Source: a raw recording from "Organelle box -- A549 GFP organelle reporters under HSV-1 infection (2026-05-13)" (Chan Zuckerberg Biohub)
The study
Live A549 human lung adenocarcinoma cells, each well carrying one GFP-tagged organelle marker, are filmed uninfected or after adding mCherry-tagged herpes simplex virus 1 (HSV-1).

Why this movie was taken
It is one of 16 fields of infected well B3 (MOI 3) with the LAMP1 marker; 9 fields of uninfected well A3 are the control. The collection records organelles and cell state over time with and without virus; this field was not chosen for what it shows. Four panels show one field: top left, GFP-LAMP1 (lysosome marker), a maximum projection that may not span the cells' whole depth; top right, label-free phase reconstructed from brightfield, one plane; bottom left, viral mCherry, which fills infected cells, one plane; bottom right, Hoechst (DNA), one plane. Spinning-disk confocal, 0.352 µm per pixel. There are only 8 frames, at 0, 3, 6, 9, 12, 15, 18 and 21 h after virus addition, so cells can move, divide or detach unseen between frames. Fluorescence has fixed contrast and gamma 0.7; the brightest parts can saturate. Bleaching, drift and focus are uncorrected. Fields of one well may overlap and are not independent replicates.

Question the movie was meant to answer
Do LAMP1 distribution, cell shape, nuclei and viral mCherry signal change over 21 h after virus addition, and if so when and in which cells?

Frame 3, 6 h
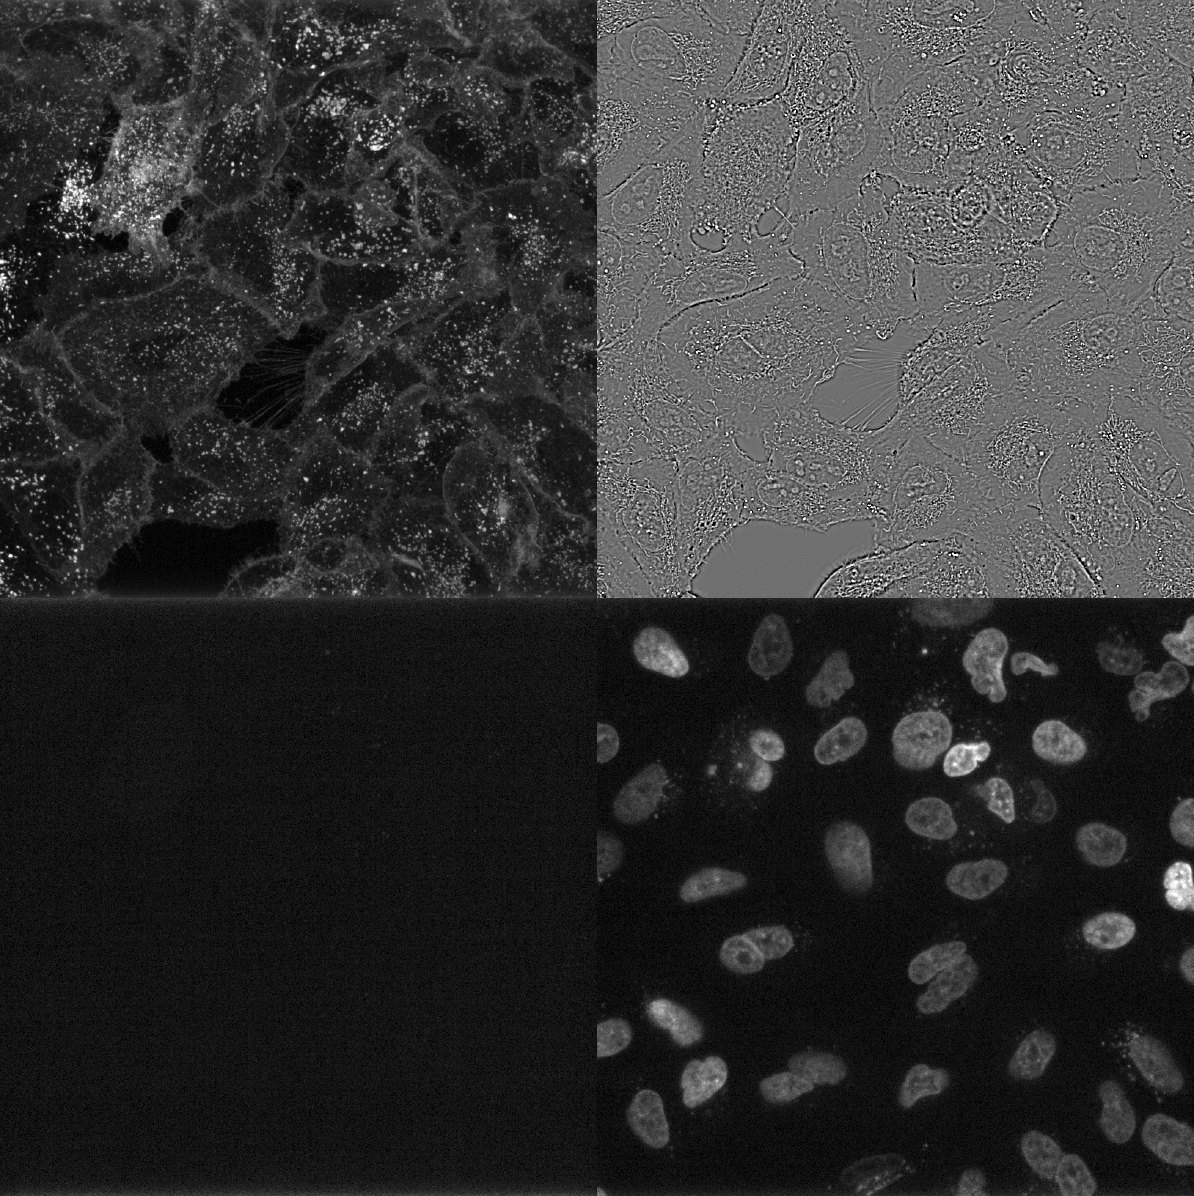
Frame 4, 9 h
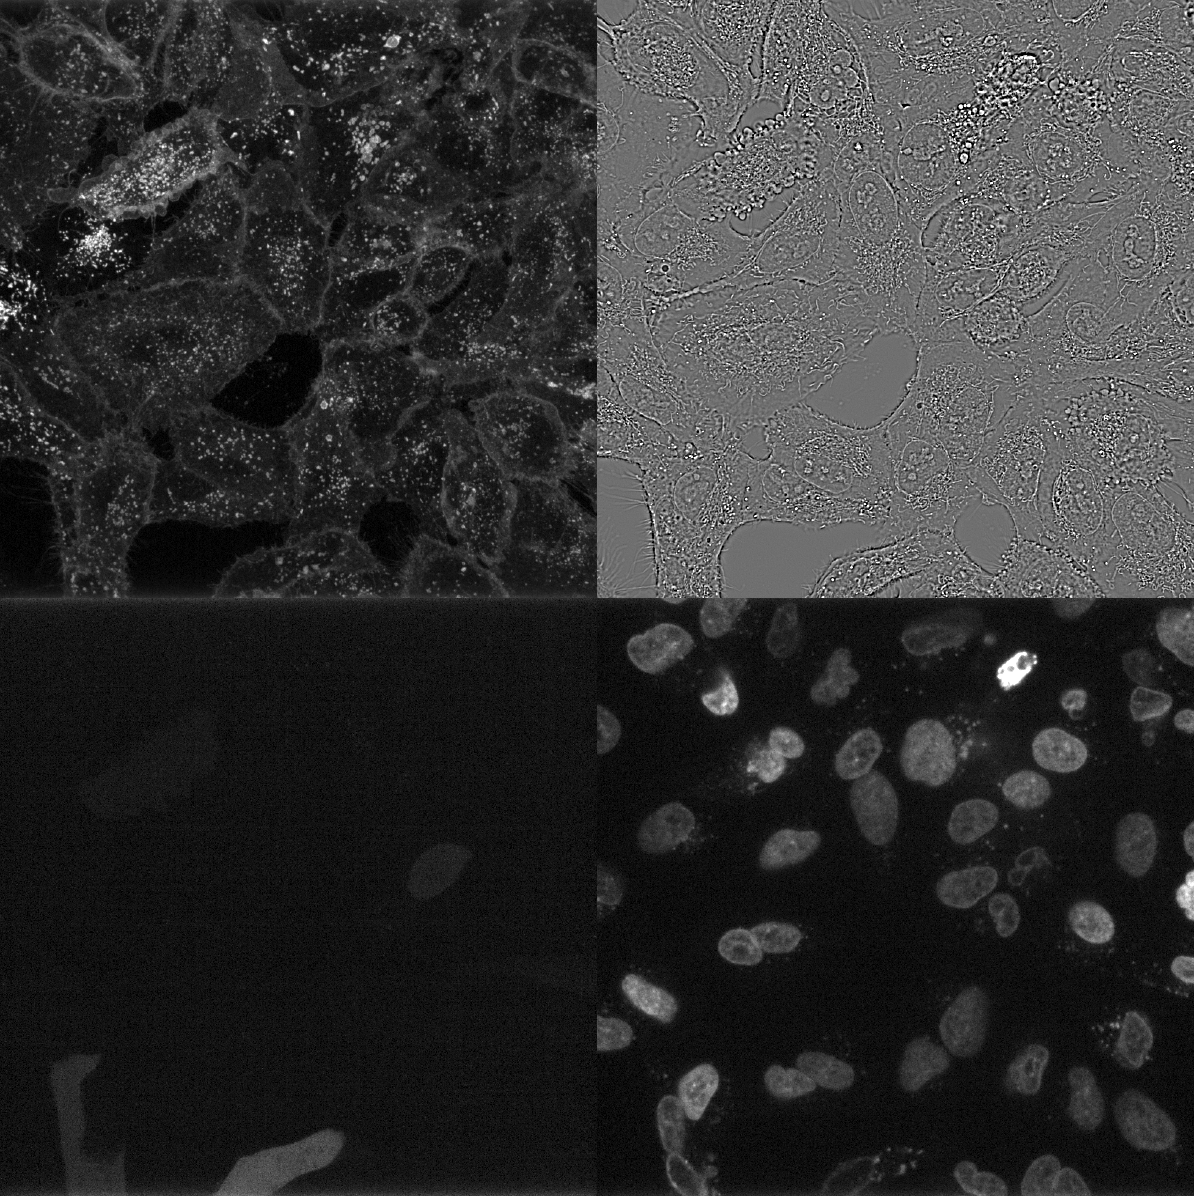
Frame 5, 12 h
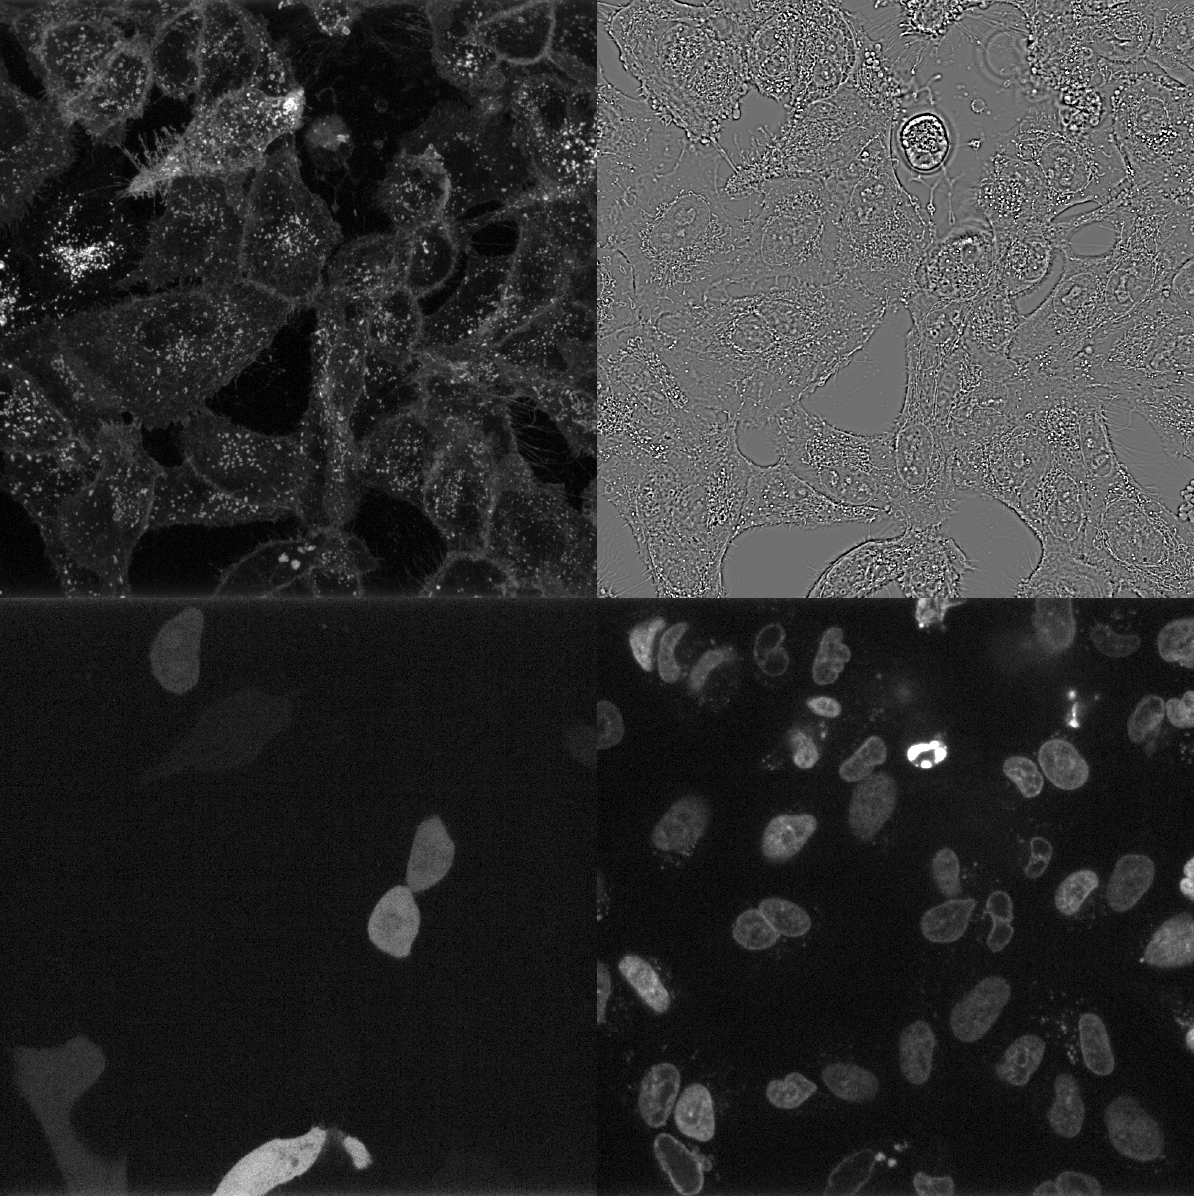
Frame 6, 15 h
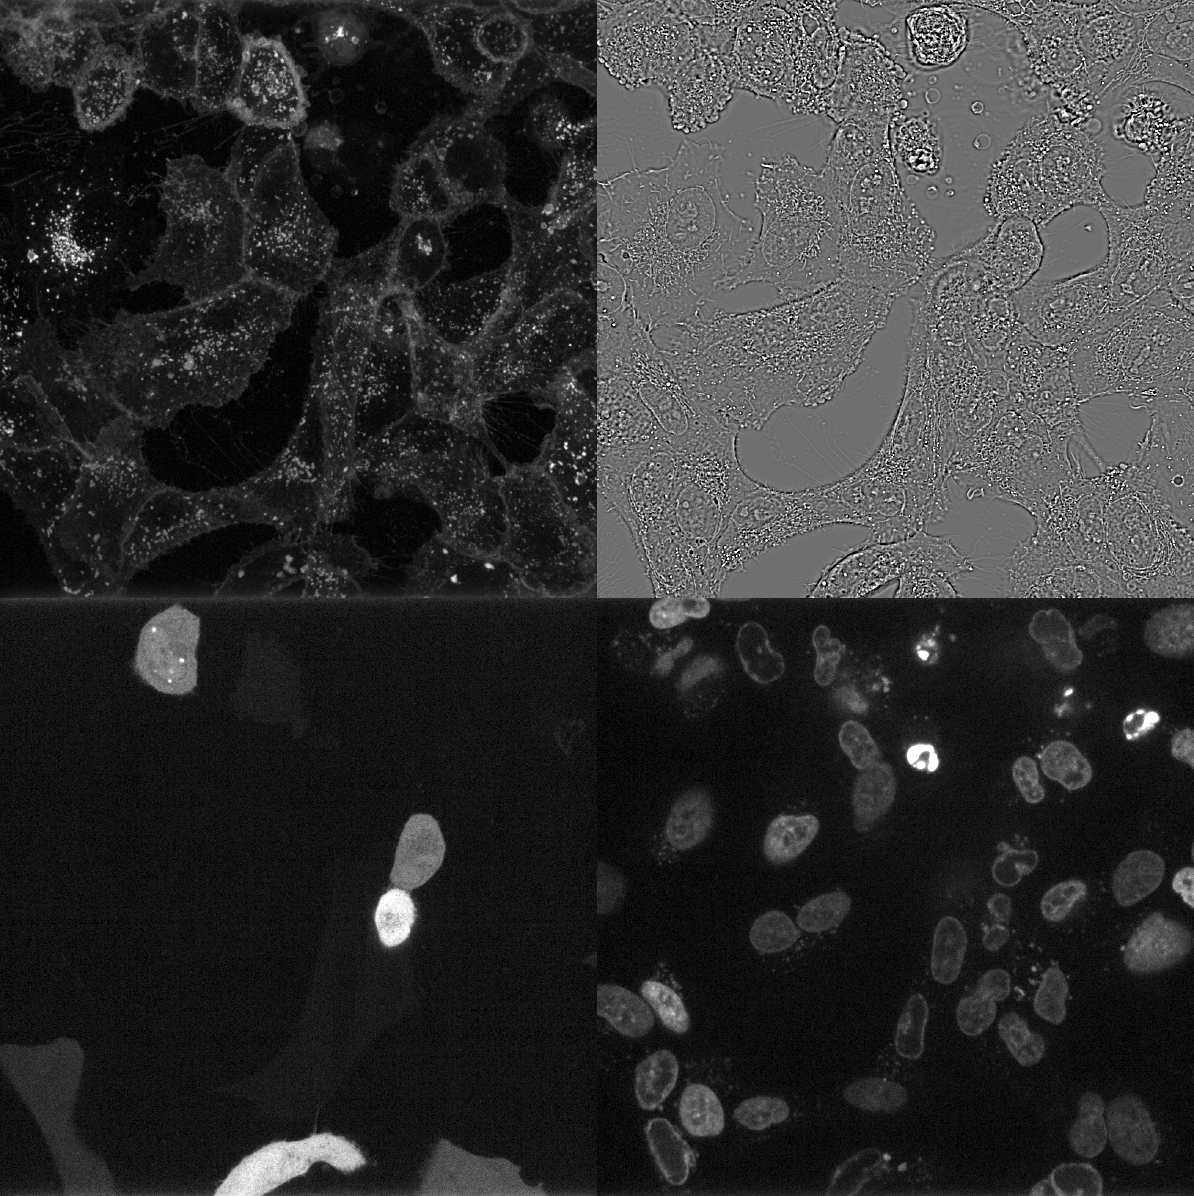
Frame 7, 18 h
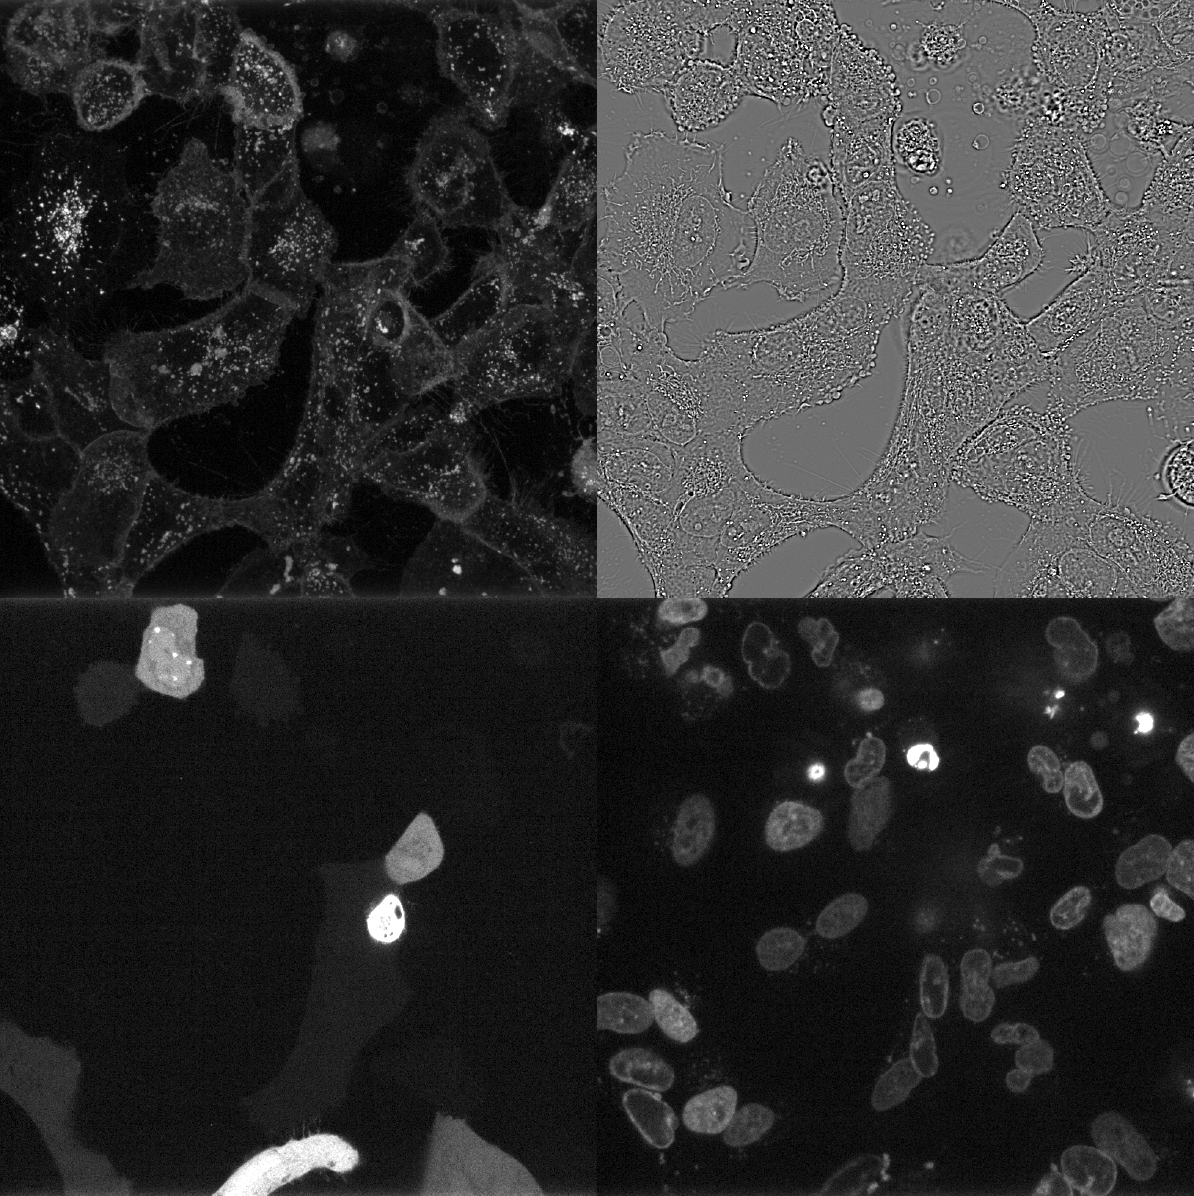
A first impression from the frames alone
The first mCherry-positive cell stays faint for 15 h and ends with its lysosomes collapsed into one mCherry-enriched mass. Seen: this cell shows the first mCherry trace at 6 h and roughly doubles by 9 h. It then stays faint to 21 h, while cells that became positive later far outshine it. It has much more LAMP1 than its neighbours, cycles between blebbed and spread shapes, and by 21 h has a Hoechst-rimmed nucleus and a compact lysosome mass with local mCherry enrichment. Inference: infection may have started early and then stalled, with viral protein or particles routed into lysosomes. A large lysosomal system, high marker expression or a stressed state could all be linked to this. Rival explanations are a weak reporter promoter state, dilution in a large cell, or autofluorescence of a lysosome mass.

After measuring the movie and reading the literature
An early, dim infected cell is not unusual
One lysosome-marker-rich cell turned faintly red earlier than any other in its field and levelled off at a low red signal, but 12 of 13 other followed cells had also nearly stopped brightening by the end, at widely different levels, and the small red spot on its lysosome cluster was seen in one frame only.

Not run or not possible: late-protein or capsid stains, lysosome perturbation, and LAMP1 at 0 h against mCherry over all fields. No cause of the cell's dimness is therefore shown.

The cell and its red signal are real. It is the first mCherry-positive cell detected in its field: 3.9 at 6 h against a null 97.5th percentile of 2.7, and nothing at 0 and 3 h when LAMP1 was as bright. A LAMP1-bright neighbour never turns red, so bleed-through is excluded for the diffuse signal. The mean rises to 18 at 12 h and is about 22 from 15 h, while LAMP1 stays four to five times the field median.

What fails is the need for a special cause. Of 13 other cells followed for at least four points in three fields of one well, 12 have nearly stopped rising in the last interval, at heights differing over 20-fold; 5 of 13 are as flat as the target over both last intervals, 8 are not. Onset does not predict final level (n=20). One B_3_13 cell follows nearly the same course at twice the height. Against this reading, the target is both the earliest and the dimmest of 20, and second in LAMP1; one such extreme can be chance. Two bright tracks are partly clipped, so their plateaus are unreliable. Heterogeneous onset and a low-expressing class are known for HSV-1.

A stalled infection is neither supported nor excluded. The 21 h nucleus has a Hoechst rim: a tight mask gives 1.63, above all 125 uninfected nucleus-timepoints, but looser masks including nearby dots give 1.19-1.33, inside that range. Rimming accompanies replication-compartment growth (abstract). Blebbing and juxtanuclear lysosome gathering are described late in infection.

The lysosome ending is overstated. The cluster holds about a quarter of interior LAMP1, and puncta remain. The red spot is 1 frame of 3: +11 at 21 h, about +1 at 15 and 18 h. It exceeds 104 uninfected or early masses (maximum +8.5), so viral mCherry is possible; yet it appears as the nucleus comes into plane. It holds about 3% of the red signal and follows the plateau, so it cannot explain it.

Imaging limits: GFP is a maximum projection and mCherry one plane, so overlap of spot and cluster is not proof of location, and a height change could reveal a spot already present. The diffuse time course could be scaled by cell height but not created by it. Gamma and clipping were inverted or noted. Identity between 12 and 15 h is inferred.

A LAMP1-to-reporter link stays open but weak: rho -0.48, or -0.42 (p 0.08) without the target, with a clear counterexample. I conclude: ordinary heterogeneity, with an ambiguous late spot.

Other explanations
1. A large lysosomal system restrains infection: about 8%. For: LAMP1 versus final mCherry rho -0.48, p 0.03, n=20; versus second point -0.46, p 0.04; sign stable in leave-one-out (-0.42 to -0.57). Against: without the target p is 0.08-0.09 in all three versions; LAMP1 was read at each cell's first tracked point, not at 0 h, in hand-picked cells; ages differ. B_3_13 left-large has LAMP1 4.7x the field and rises 26 to 179 in 3 h. LAMP1-GFP may report transgene level. The needed test (0 h LAMP1 over 16 fields) was not run: cells cannot be tracked back reliably at 3 h and only 4 infected fields could be opened.
2. mCherry delivered to lysosomes as the cause of the plateau: about 2%. The spot is absent at 15 and 18 h, after the plateau began, and holds about 3% of the red signal (212 px x 11 of 85,000).
3. The spot alone: mCherry in lysosomes about 40%, autofluorescence about 35%, local focus or thickness about 25%. Uninfected masses reach +7.2 (n=39 mass-timepoints, mean 1.8), early ones in this well +8.5 (n=65); +11.3 exceeds all 104, which favours a viral part, but one frame is not enough.
4. GFP bleed-through for the diffuse signal: excluded by 0 h, 3 h and the neighbour.
5. Dilution in a large cell: unlikely; area falls from 926 to 491 µm2 (9-21 h) while the mean goes 11.7 to 22.3 and stays low. Volume unknown.
6. Abortive low-expressing infection: about 15%; needs ICP4 and late-protein stains, impossible here.

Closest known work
Nearest opened: PMC5671993 (passages): mCherry-NLS HSV-1, MOI 5, Vero, single-cell time-lapse, onset differing by more than 3 h. Same: asynchronous onset in single cells. Differs: nuclear reporter, 12 h, no LAMP1.
PMC10374626 (opened, passages): low-expressing abortive, intermediate secondary and high-expressing primary HSV-1 infections. Same: low expressers are a recognised class. Differs: marker maps; no LAMP1 hit in the passages returned.
PMC5676043 (opened, passages): cell state predicts initiation of HSV-1 expression in H1299. Differs: initiation, not plateau height.
PMC7948757 (opened): lysosomes gather near juxtanuclear gC-rich membranes late; rounding and blebbing. Differs: fibroblasts, SiR-lysosome.
PMC6832731, PMC5378911 (not opened, abstracts): chromatin margination. PMC3931630 (not opened, abstract): mCherry can be cleaved from a lysosomal fusion; lead only.
Left as new: only the unproven weak link of LAMP1 brightness to reporter level, and one single-frame spot.

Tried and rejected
Bleed-through: rejected for the diffuse signal. Pixel correlation of mCherry with LAMP1 in the cell: none at 6-18 h (smoothed r -0.04 to 0.04), 0.44 at 21 h. Same enrichment over other late masses: the larger excesses are beside bright cells; neighbour TL cell -0.2 to +1.0. Early onset gives low level: rejected (rho 0.05). Whole-frame Hoechst sharpness is steady, so the focus concern is local. Automatic nuclear segmentation missed the target nucleus; hand-seeded masks gave threshold-dependent ratios. A B_3_8 cell with mCherry puncta has puncta over and beside nuclei, not shown to be lysosomal. My first draft miscounted long tracks as 13; there are 14.

